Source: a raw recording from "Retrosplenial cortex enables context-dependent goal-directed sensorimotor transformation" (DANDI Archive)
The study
Thirsty head-fixed mice learn to lick for water within 1 s of a 3 ms deflection of one whisker, but only while one of two background noises plays (alternating every 20 trials). Licking after a tone is always rewarded. The authors ask how context changes cortical activity from sensation to movement.

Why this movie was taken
It is one excerpt from a collection of widefield sessions, not chosen for what it shows. Awake mouse RD039; left dorsal cortex through the cleared skull. GCaMP6f in layer 2/3 excitatory neurons (line inferred): brighter means more population calcium, but blood volume also alters brightness, uncorrected. Single panel, dF/F minus each pixel's 25th percentile, black -2.3%, white +3.8%. Anterior right, lateral up, midline at bottom; top right corner is outside the brain. Approximate positions (% from left, top): whisker S1 (36,42), whisker S2 (34,26), tongue/jaw M1 (74,52), whisker M1/M2 (70,81), retrosplenial (43,90). 200 frames, 0-29.85 s, each averaging 15 raw frames (about 0.15 s); single cells unresolved; stated pixel 27.8 µm. Pink noise (whisker rewarded): 2.9 s whisker deflection, lick ~3.2 s, water; 14.4 s no-stimulus trial, no lick response; 22.2 s no-stimulus trial, lick ~22.4 s, no water. Other movements are unlisted.

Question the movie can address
Does cortical brightness change around the whisker deflection, licks and no-stimulus trials, and where and when?

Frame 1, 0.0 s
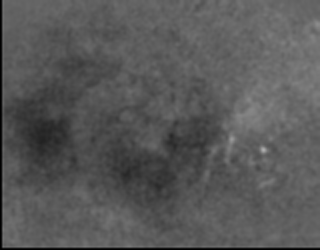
The left dorsal cortex of this thirsty mouse is in a quiet, low-activity state, about 3 s before the whisker is deflected. Excitatory layer 2/3 neurons carry GCaMP6f, so each patch reports the summed calcium of many cells and their processes, mixed with changes in blood volume.

In mice, a whisker deflection reaches S1 through brainstem and thalamus within tens of milliseconds and S2 only a few milliseconds later (PMC6972923), then spreads to whisker motor cortex; licking recruits tongue/jaw motor cortex and broader areas. Pink noise here marks the whisker as rewarded, so this session can show how a brief touch becomes a lick, and what a lick without touch looks like. At 0.15 s per frame, the earliest relay steps will blur together.

Most of the cortex now sits near its own baseline. Activity is lowest in a posterior patch, probably visual cortex, and in medial parietal and central territory, probably including limb and trunk areas, where the signal falls roughly 1% below baseline. Whisker S1 and S2 show no focal activation. Frontal cortex beside tongue/jaw M1 is slightly brighter, possibly from spontaneous activity or small movements. The thin bright streaks there look like vessel edges, so blood flow or slight brain motion explains them better than firing.

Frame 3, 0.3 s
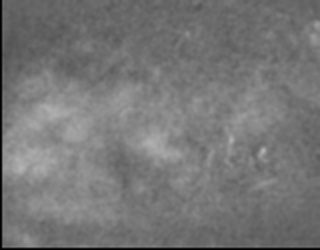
Excitatory populations in central, whisker and posterior cortex become active together within 0.3 s, with no whisker deflection to drive them. A compact central patch, medial and anterior to whisker S1 and probably limb or trunk sensory cortex, leads at 0.15 s while the wider cortex starts to rise. Posterior territory, probably visual and neighbouring association cortex, follows at 0.3 s, climbing from about 1% below baseline to roughly 1% above. Whisker S1 takes part, rising by about 1.5% to just over 1% above baseline; S2 and frontal cortex gain less than 1%. S1 brightening alone is therefore no proof of touch, and so broad a rise does not resemble a touch response.

Such a fast rise fits calcium entering firing neurons better than blood volume, which usually shifts over about a second. A small limb or postural movement, or a spontaneous wave of cortical excitability, could explain it; unlisted movements leave this open. The earlier "quiet state" now looks more like a brief trough in ongoing fluctuations, meaning later touch and lick responses must be judged against this background.

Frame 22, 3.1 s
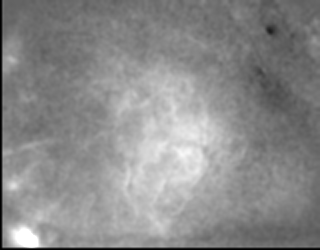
The touch first appears as a small whisker-area rise, then a larger central response overtakes it. At 3.0 s, the first frame after the deflection, excitatory populations in whisker S1 climb by about 0.9% to 2.2% above baseline and S2 by about 0.5%, while tongue/jaw S1 slips. Trained mice in a related task also activate S1 and S2, with a brief orofacial decrease (PMC8285666). S1 was already creeping up, so only the step is probably touch-driven.

By 3.1 s, around the first lick, central sensorimotor cortex peaks near 3%, in probable limb and trunk cortex reaching toward tongue/jaw M1, while S1 already weakens. This looks like movement preparation, the lick and accompanying body movement. A calcium-insensitive GFP mouse in the same task also brightens medially by 1-2% at this stage, so motion or blood inflates it; sharp vessel outlines and an intense spot at the posterior midline point the same way. The GFP mouse shows no S1 step at 3.0 s.

Before the touch, the limb or trunk patch flared above 2% at 0.8 s. Posterior cortex swung to almost 1% below baseline at 1.2 s, recovered by 2.2 s, then dimmed again. The touch thus met cortex in mid-fluctuation.

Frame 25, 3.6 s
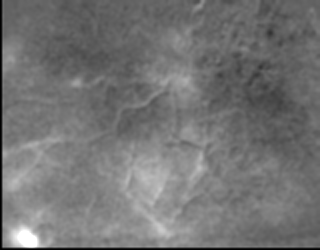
Central sensorimotor cortex leaves its broadly active state within 0.5 s, in the moments after the first lick. Excitatory populations around whisker S1 settle first, returning near baseline by about 3.5 s, while a focus between S1 and tongue/jaw M1 stays active and then shrinks. By 3.6 s activity remains in a medial patch, probably limb or trunk cortex, still about 2% above baseline, and more weakly in a lateral focus anterior to S1, probably face or mouth sensory cortex.

Firing has probably dropped through local inhibition and loss of the initial drive, while GCaMP6f calcium clears over a few hundred milliseconds. The lateral focus was already part of the earlier activation, so it outlasts its neighbours rather than being newly recruited; tongue and water contact could help sustain it. Tongue/jaw M1 shows no strong sustained rise.

Paired light and dark vessel edges sharpen by 3.6 s, suggesting brain motion during licking; similar edges appear in a GFP mouse doing this task, where calcium cannot cause them. Rising blood volume could add to the dimming.

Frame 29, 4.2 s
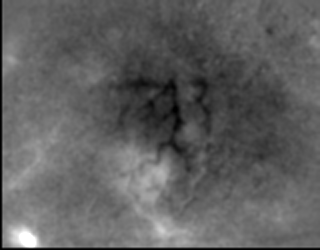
Blood flow now appears to be responding in the central sensorimotor cortex that was active around the touch and lick. From 4.1 s a branching set of surface vessels between whisker S1 and tongue/jaw M1 darkens as solid lines, reaching about 2% below baseline by 4.2 s, while the surrounding tissue dims more diffusely. Active neurons and astrocytes are known to signal arterioles to dilate; the extra haemoglobin absorbs light, and intrinsic darkening in other mice starts about 1 s after a stimulus (PMC8285666). A GFP mouse in this task darkens in the same central territory 1-2 s after it moves, so this dimming cannot be read simply as neuronal silence, although falling calcium probably contributes. The lateral focus, possibly face or mouth cortex, is lost within it.

Excitatory populations in the medial patch, probably limb or trunk cortex, do the opposite. They never went quiet: they intensify from about 2% at 3.6 s to above 3% at 3.9 s, then fall back to about 1.5%. A body movement during licking or drinking could drive this local burst. Tongue/jaw M1 still shows no focal rise.

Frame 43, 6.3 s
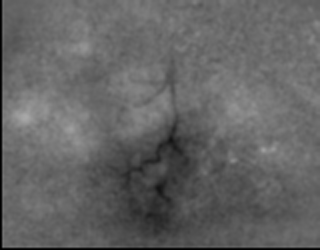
The vascular response to the lick-related activity passes its peak and retreats medially. The branching surface vessels in central sensorimotor cortex darken further by 4.5 s and stay strongly dark to about 6.0 s; by 6.3 s the lateral trunk has faded, but the medial branches and the tissue around them are still dark. The tree tapers from lateral to medial, as a middle cerebral artery branch would, so arteriolar dilation followed by relaxation is the likely cause, though a vein cannot be excluded. In a GFP mouse the dark territory also drifts medially over 2-3 s, so the drift does not require calcium.

Excitatory populations in the medial patch, probably limb or trunk cortex, remain active until about 5.4 s, outlasting the first lick by 2 s. Continued licking or body movement could sustain them. The patch drops to baseline by 5.6 s and the surrounding tissue lies below baseline at 6.3 s, when late blood delivery probably adds to falling calcium.

Tissue beside whisker S1 has recovered, while posterior cortex, probably visual or association areas, becomes mildly active again. The posterior midline spot vanishes between 4.5 and 4.8 s, so it adds no evidence of local firing.

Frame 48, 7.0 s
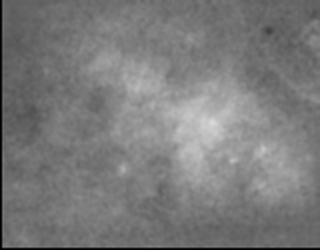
Excitatory populations launch a new event in sensorimotor cortex with no whisker deflection to trigger it, and it builds in stages from lateral to central cortex. Around 6.5 s a patch posterolateral to S2, possibly auditory cortex, becomes active while the posterior focus fades. By 6.8-6.9 s activity forms a band from there along the anterolateral edge of whisker S1. A separate area beside tongue/jaw M1, already mildly raised, strengthens in parallel and by 7.0 s joins the band, reaching over 2% above baseline; a frontal-medial patch, probably secondary motor cortex, also rises. Two sites rising in parallel argue against a single travelling wave. Unlisted whisking, licking or postural movement could drive this, as could spontaneous activity.

The vascular response ends meanwhile: the medial branches are still dark at 6.5 s and fade by 7.0 s. Vessel relaxation probably explains this, with rising calcium brightening the surrounding tissue.

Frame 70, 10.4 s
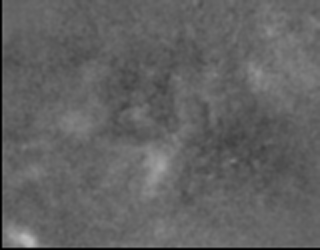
Cortical excitability keeps switching between regions without a whisker deflection, and one switch repeats the pattern seen around the lick. The sensorimotor event of 7.0 s breaks up by 7.7 s: posterior populations, probably visual or association cortex, become active while medial limb or trunk cortex drops below baseline. At 8.1 s a focus in lateral whisker S1, bordering S2, is active, and by 8.4 s S1 exceeds 2%, matching its level after touch. Self-generated whisking could drive it, as could spontaneous activity, so S1 activation alone does not identify a delivered touch.

By 8.7 s central and posterior populations are broadly active; the balance then shifts to posterior cortex at 9.3 s. At 9.6 s central, limb or trunk and retrosplenial territory jumps by 1-1.5% within one frame, with bright vessel outlines and the intense posterior midline spot, closely matching the change at 3.1 s. An unlisted lick or body movement is therefore likely, although motion or blood inflates both events. As after the lick, the medial patch outlasts its surroundings, at over 2% near 10.2 s.

By 10.4 s most activity has collapsed. Tissue around S1 and tongue/jaw M1 is slightly below baseline, probably from falling calcium and added blood.

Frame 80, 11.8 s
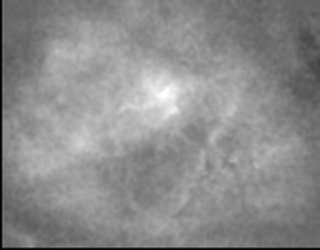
Blood delivery first masks the neuronal signal, then excitatory populations across sensorimotor and posterior cortex become active without a whisker deflection. From 10.5 to 11.1 s a branching pattern darkens across central cortex, with tissue about 1% or more below baseline. It follows the 9.6 s activity by about a second, as after the lick, supporting repeated vascular responses, though falling calcium probably contributes.

By 11.4 s two separate sites recover and rise: the patch posterolateral to S2, possibly auditory cortex, and a focus anterior to S1, probably face or mouth cortex. By 11.8 s activity spreads broadly, peaking over 3% at that focus. The posterolateral site also took part in the 7.0 s event, suggesting a recurring network state or self-generated movement.

Medial limb or trunk cortex, still active at 10.4 s, lags, perhaps because its blood response is later.

The posterior midline spot returns at 10.5-11.5 s, weaker than at 9.6-9.8 s, while the cortex is dark. The mouse may be moving again, or the head settling, so the spot marks displacement better than it marks any cortical activity.

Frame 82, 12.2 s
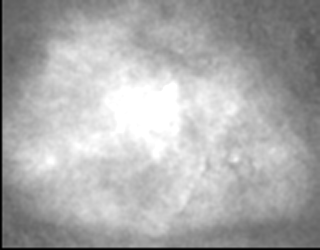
Excitatory populations across the dorsal cortex surge together, producing the strongest activity seen so far with no whisker deflection. The focus anterior to whisker S1, probably face or mouth sensory cortex, expands posteriorly and medially within 0.3 s. By 12.2 s it covers whisker S1 itself and exceeds the 3.8% display limit, so its true peak is hidden. Posterior cortex, probably visual or association areas, rises in parallel with a small focus of its own, while tongue/jaw M1 and frontal-medial cortex brighten more moderately. Medial limb or trunk cortex rises too but still lags.

The speed favours calcium entering firing neurons, with local excitation and shared thalamic or arousal input probably recruiting distant areas together. Self-generated whisking, facial or body movement could drive it. The posterior midline spot is almost absent, so the brain displacement seen around the lick explains little of this. Blood leaving vessels after the 10.5-11.1 s dimming may add brightness, particularly where vessel edges lit up first.

This surge exceeds the touch-lick response at 3.1 s, so amplitude alone cannot identify a task response.

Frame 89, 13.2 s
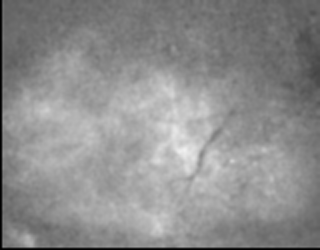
The surge travels forward as it ends. The focus over whisker S1 and the cortex anterior to it is still beyond the display limit at 12.3 s and fades from 12.4 s. A second focus then stands out at tongue/jaw S1, lateral and posterior to tongue/jaw M1, and fades between 12.8 and 12.9 s; central cortex just medial to it peaks at about the same time. This order could reflect recruitment along the body map from whiskers to mouth, or successive parts of a facial movement; no lick is listed here, but movement is unrecorded. Medial limb or trunk cortex catches up by about 12.6 s, while the rest declines, so its lag was a delay rather than absence from the event.

From 12.9 s a vessel beside the second focus darkens progressively, within half a second of that peak. Arteriolar dilation is again likely, though most surrounding tissue is still 1-2% above baseline, so the general decline looks largely like clearing calcium. Bright vessel outlines exposed at 12.4 s suggest blood or motion inflated the first focus.

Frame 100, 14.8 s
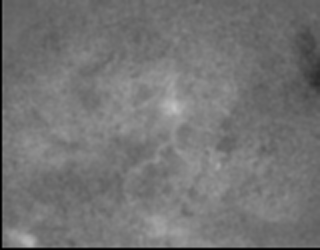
Cortical excitability winds down into the no-stimulus trial at 14.4 s, and the trial itself evokes no broad response. Excitatory populations were still 1-2% above baseline at 13.2 s; by 13.8 s medial cortex has dimmed, leaving a band from posterior cortex, probably visual or association areas, across medial S1 to a focus anteromedial to it. By 14.3 s the posterior part has faded, and by 14.8 s most tissue is near baseline. Small foci anterior to S1 keep shifting, one remaining at 14.8 s in probable face or mouth cortex. Spontaneous firing or small facial movements could drive them, so linking that last focus to the trial would be speculative.

The vessel beside tongue/jaw M1 stays dark until about 14.3 s, then fades, while a thinner posterior vessel darkens at 13.8-14.3 s. Both fit delayed dilation after the surge. The central branches instead stay brighter than the surrounding tissue, perhaps from reduced blood volume or motion. Clearing calcium probably explains much of the decline, with blood adding locally.

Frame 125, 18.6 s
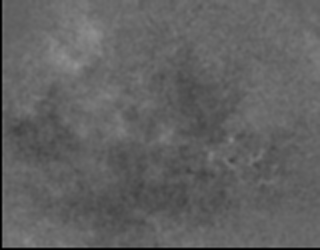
Excitatory populations mount another spontaneous event, then a movement-like change ends it and cortex falls back to a low-activity state. By 15.5 s two separate regions are active: probable face or mouth cortex anterior to whisker S1, and a posterior band, probably visual or association cortex. Activity spreads toward tongue/jaw M1 by 16.1 s and is broad at 16.8 s, about 1-2% above baseline, including medial cortex. No stimulus or listed lick occurs here, so arousal is a possible driver.

At 17.5 s central cortex jumps to about 2% within one frame while whisker S1 falls, and the posterior midline spot returns. The first lick and the 9.6 s event looked similar, only stronger, so an unlisted lick or body movement is likely.

By 18.0 s activity has collapsed, with whisker S1 roughly 1% below baseline. A focus at tongue/jaw M1 lingers, the medial patch flares briefly at 18.3 s, and central and medial tissue darkens by 18.6 s. The speed suggests reduced firing and clearing calcium. The branching vessels, bright until 17.4 s, blend into the tissue at 18.0 s, so refilling with blood probably adds to the fall.

The patch posterolateral to S2 joins by 16.8 s and outlasts the rest, so it does not always lead these events.

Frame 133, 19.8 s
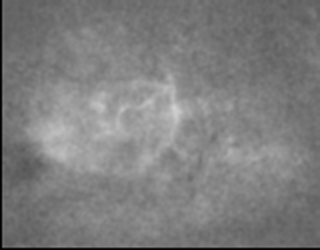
Sensorimotor cortex flips from suppressed to active without a whisker deflection, more than 2 s before the next trial. Activity first moves medially from the patch posterolateral to S2, and by 19.1-19.4 s excitatory populations in posterior cortex, probably visual or association areas, and medial whisker S1 are active. Meanwhile two areas, probably face or mouth cortex and medial limb or trunk cortex, sink about half a percent below baseline.

By 19.6 s these same two areas have become local peaks, and posterior cortex and frontal tissue medial to tongue/jaw M1 rise with them. Reversal within about 0.2-0.3 s favours calcium entry during firing; release from inhibition, or a movement recruiting body and face areas, could drive it. Both peaks have blended or faded by 19.8 s, while posterior cortex and S1 reach about 2% above baseline.

The branching vessels brighten equally fast, probably from brain motion or reduced blood volume, so the peak along them near anterior S1 may not be neuronal.

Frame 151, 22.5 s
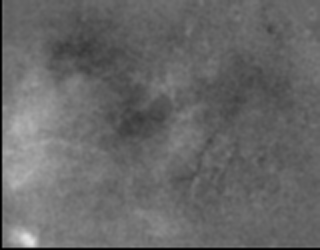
A lick without touch engages the same central territory as the lick after touch, but whisker S1 shows no touch-like step. The posterolateral patch activates briefly at 20.3 s, then activity narrows by 20.7 s to anterior whisker S1 and probable face or mouth cortex. From 20.9 s a broad posterior area, probably visual cortex, falls more than 1% below baseline and stays dark until 22.1 s. It lacks a vessel tree, so reduced firing probably contributes, while blood drawn in after the 19.8 s activity could prolong it.

At 22.1 s a compact focus anterior to S1 flares to nearly 3%, beside bright vessels that may inflate it. At 22.2 s, as the trial begins, a second focus appears medial to tongue/jaw S1 and posterior cortex rebounds by over 1% in one frame. The pattern resembles 3.1 s, posterior midline spot included, and starts before the trial and the detected lick at 22.4 s, so a body movement was probably already under way. S1 itself reaches only about 1%.

By 22.5 s, just after the lick, both foci have collapsed, and S1's medial edge, the posterolateral patch and tissue lateral to tongue/jaw M1 are below baseline. This central activity therefore needs no touch.

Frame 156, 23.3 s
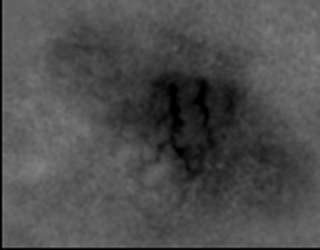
Blood delivery again appears to follow activity around a lick, this time with neither touch nor water. A vessel between whisker S1 and tongue/jaw M1 darkens by 22.9 s and eases slightly at 23.1 s; by 23.3 s two parallel branches reach the lower display limit, about 1.1 s after the 22.1-22.2 s activity. Arteriolar dilation fits that delay, but the final jump within 0.15 s is fast for dilation alone, so brain motion probably adds to it. Surrounding tissue and frontal-medial motor cortex also dim, probably from added blood and falling calcium together.

Excitatory populations in the medial patch, probably limb or trunk cortex, do the opposite: they stand out from their surroundings from 22.8 s and reach about 1% above baseline at 23.1 s, then largely fade. Nearly the whole field brightens by about 0.4% in that 23.1 s frame, so the patch's own rise is smaller than it looks. Similar bursts came about 0.7 s after the first lick and after the unlisted 9.6 s event, so drinking is not needed to start it; a postural or limb movement could be. Its shorter life here may reflect the missing water, though this is one comparison. Posterior cortex's rebound weakens.

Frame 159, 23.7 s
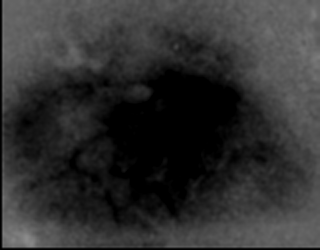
Blood volume probably surges through central cortex, giving the strongest darkening so far about 1.3 s after the lick without touch or water. The two branches between whisker S1 and tongue/jaw M1 broaden at 23.4 s. By 23.6 s the tissue between them has passed the lower display limit, and by 23.7 s dark territory engulfs much of medial S1 and limb or trunk cortex, with finer posterior and medial branches following. Vessels first, tissue next fits dilating arterioles filling smaller vessels.

Excitatory populations probably fall quieter too, but this tissue was near its low-activity baseline, so lost calcium alone hardly explains a drop beyond 2.3%. The speed suggests body movement or a blood-pressure change may add to local dilation. Lateral and frontal margins are largely spared, arguing against uniform loss of light.

This sustained spread weakens my brain-motion explanation for the 23.3 s jump. Neuronal activity beneath is now hidden; a small island beside anterior S1 stays less dark, perhaps from sparser vessels or residual firing.

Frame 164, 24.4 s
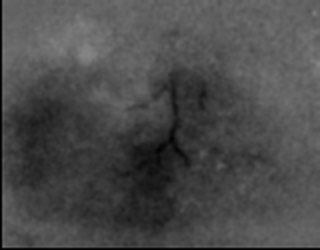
The blood-volume surge retreats unevenly: tissue around S1 and anterior sensorimotor cortex recovers first, while the branching vessels and a medial patch lag. By 24.0 s the darkest territory has drawn back from S1 and anterior sensorimotor cortex; by 24.4 s only the vessels, the medial patch, probably limb or trunk cortex, and posterior cortex remain strongly dark. Tissue recovers within about 0.5 s, fast for vessel relaxation alone, so rising calcium or brain motion probably contributes.

Posterior cortex, probably visual or association areas, jumps from about 2% below baseline to near baseline between 24.1 and 24.3 s, then falls back by about 1%. Whisker S1 rises in the same frame but keeps its gain. A brief burst of firing or brain motion could explain the posterior flicker. As it dims, excitatory populations posterolateral to S2 reach nearly 1% above baseline, with no whisker deflection.

The less-dark island has not stayed put: a focus nearer the vessel replaces it by 24.1 s, then fades, so sparse vessels explain it poorly.

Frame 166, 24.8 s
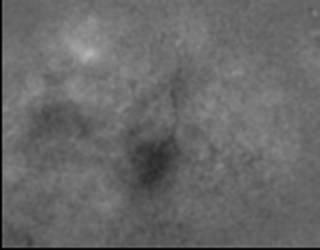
The cortex climbs out of its low-activity state within about 0.3 s, except in probable limb or trunk cortex. The vessel branches fade first, about halfway by 24.6 s, and by 24.8 s only a thin trunk remains while most tissue is near or just above baseline. The medial patch at their ends stays about 1% below baseline, the last place to recover. That patch was active near 23.1 s, so blood lingering in its small vessels fits the delay, though suppressed firing could also keep it dark.

Posterior cortex, probably visual or association areas, brightens from its medial side, leaving a shrinking dim area behind whisker S1. So fast a recovery suggests resumed firing or brain motion as well as blood leaving.

Excitatory populations posterolateral to S2, possibly auditory cortex, sharpen steadily to nearly 2% above baseline. They rise ahead of the rest, as before the 7.0 and 11.8 s events, with no whisker deflection.

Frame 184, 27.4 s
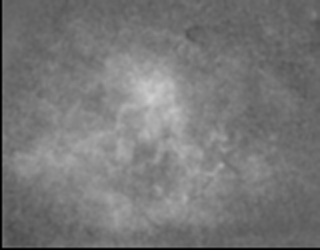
Excitatory populations run through a full cycle of activation, quieting and reactivation without a whisker deflection or listed lick. The posterolateral patch again leads, fading as frontal tissue anteromedial to tongue/jaw M1 rises by 25.2 s. By 25.6 s activity has moved to foci in probable face or mouth cortex, central cortex and whisker S1 itself, reaching nearly 3% above baseline, with a separate posterior patch. Self-generated whisking or facial movement could drive this, as could spontaneous activity.

The foci weaken by 26.1 s, while tissue behind S1 becomes briefly active. By 26.6 s S1 and posterior cortex are about 1% below baseline. No branching vessels darken strongly, and the main earlier foci are not the darkest sites, so reduced firing and clearing calcium probably dominate; the strong vascular response does not follow every event.

A posterior-medial rim, probably including retrosplenial cortex, stays mildly active. By 27.4 s face or mouth cortex is active again at over 2%, joined by a posterior band; sharp medial vessel outlines suggest that motion or blood contributes.

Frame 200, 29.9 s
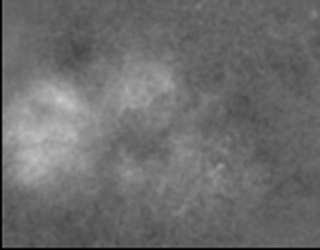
Excitatory populations across posterior and central cortex surge together without a whisker deflection or listed lick, then quiet before posterior cortex restarts and comes to dominate. By 27.9 s the medial rim, probably including retrosplenial cortex, peaks above 3%, with foci at S1's medial edge and posterolateral to S2. Frontal cortex rises less. Arousal or an unrecorded movement could recruit these areas; the posterior midline spot is absent, so the displacement seen around the licks is not the cause, though blood near the midline may inflate the medial peak.

After 28.2 s activity declines, and by 29.1 s posterior tissue has returned to baseline, slightly below it near the midline, while anterior S1 and adjoining cortex stay active. A thin medial vessel darkens at 28.7-29.1 s, fitting delayed dilation, but the wider decline probably reflects clearing calcium.

Two posterior foci then appear by 29.4 s and broaden by 29.9 s into a patch about 2% above baseline, probably visual cortex, while whisker S1 and the cortex anterior to it hold at about 1%. Tissue posterolateral to S2 is below baseline, so that patch is not needed to lead such events. The movie ends with regional activity still shifting, so one touch and two licks cannot establish task-specific responses.

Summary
Excitatory layer 2/3 populations repeatedly switch between low and high activity, regionally or together, while delayed vascular changes reshape the signal. From a trough at 0.0 s, central, whisker and posterior cortex became active by 0.3 s. Just after the touch, whisker S1 and S2 stepped up at 3.0 s; around the first lick, central sensorimotor cortex peaked near 3% at 3.1 s, then mostly settled by 3.6 s. Probable limb or trunk cortex intensified to above 3% at 3.9 s and stayed active until about 5.4 s. Vessels darkened from 4.1 s and faded by 7.0 s, probably as arterioles dilated and relaxed.

Other events followed without touch or listed licks, at 7.0, 11.8, 16.8, 19.8, 25.6 and 27.9 s, the strongest at 12.2 s. Self-generated movement, arousal or recurrent network excitation could drive them. Two more, at 9.6 and 17.5 s, resembled the lick frames and were probably unlisted licks or body movements. Activity anterior to S1 at 22.1 s and in central cortex at 22.2 s preceded the untouched, unrewarded lick; strong vessel and tissue darkening followed at 23.3-23.7 s. By 29.9 s posterior cortex, probably visual, dominated while frontal cortex was quiet.

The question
Mostly yes for where and when, only partly for why. After the deflection, whisker S1 rises by about 0.9% and S2 by 0.5% within the first frame, at 3.0 s, while tongue/jaw S1 falls slightly; no other frame in the movie combines these changes. Touches without a lick in another mouse also raise S1 and S2, and a GFP mouse shows no S1 step at 3.0 s, so this is probably the sensory response. Around the lick, central and medial cortex brightens at 3.1 s with vessel outlines and a midline spot. Much the same change accompanies the untouched lick at 22.2 s, beginning before the detected lick, and occurs at 9.6 s and, more weakly, at 17.5 s; it probably reflects movement, partly brain motion. Tongue/jaw M1 shows no strong sustained rise. The no-stimulus trial at 14.4 s evokes no broad response; at the second, S1 reaches only about 1%. The larger event at 12.2 s shows that amplitude is not task-specific. One touch, two licks, coarse timing and uncorrected blood volume cannot separate preparation from movement.

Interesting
1. Vascular darkening does not scale simply with the preceding activity. The 12.2 s surge left only thin dark vessels at 13.2-14.3 s, whereas the smaller 22.1 s event preceded tissue-wide darkening at 23.6 s. Missing water is not the explanation: this mouse darkened as widely after a rewarded lick in another recording. A GFP mouse darkens in the same central territory, so blood is a likely cause. Movement, blood pressure or arousal may alter neurovascular coupling. I am moderately sure of the mismatch, not its cause. Interleaved haemoglobin-sensitive reflectance, with pupil and body video, would test this.

2. A patch posterolateral to S2, close to the atlas position of auditory cortex, became active early in the events of 7.0, 11.8 and 25.6 s, but not in all events. It could help to start a network state, or share an input with other regions. Confidence is low. Tone mapping, many aligned events and local silencing would help.

3. Probable limb or trunk cortex was active about 0.7 s after both licks, longer after the rewarded one, and again after the 9.6 and 17.5 s events. In this mouse's other recording it also outlasted licks after touch and after a tone, so it follows movement rather than touch. Posture may drive it, with drinking prolonging it; a GFP mouse brightens here by up to 1.8% around movement, so part is not calcium. Confidence is moderate for the link to movement and low for drinking; limb tracking, reward omission and haemodynamic correction could test it.

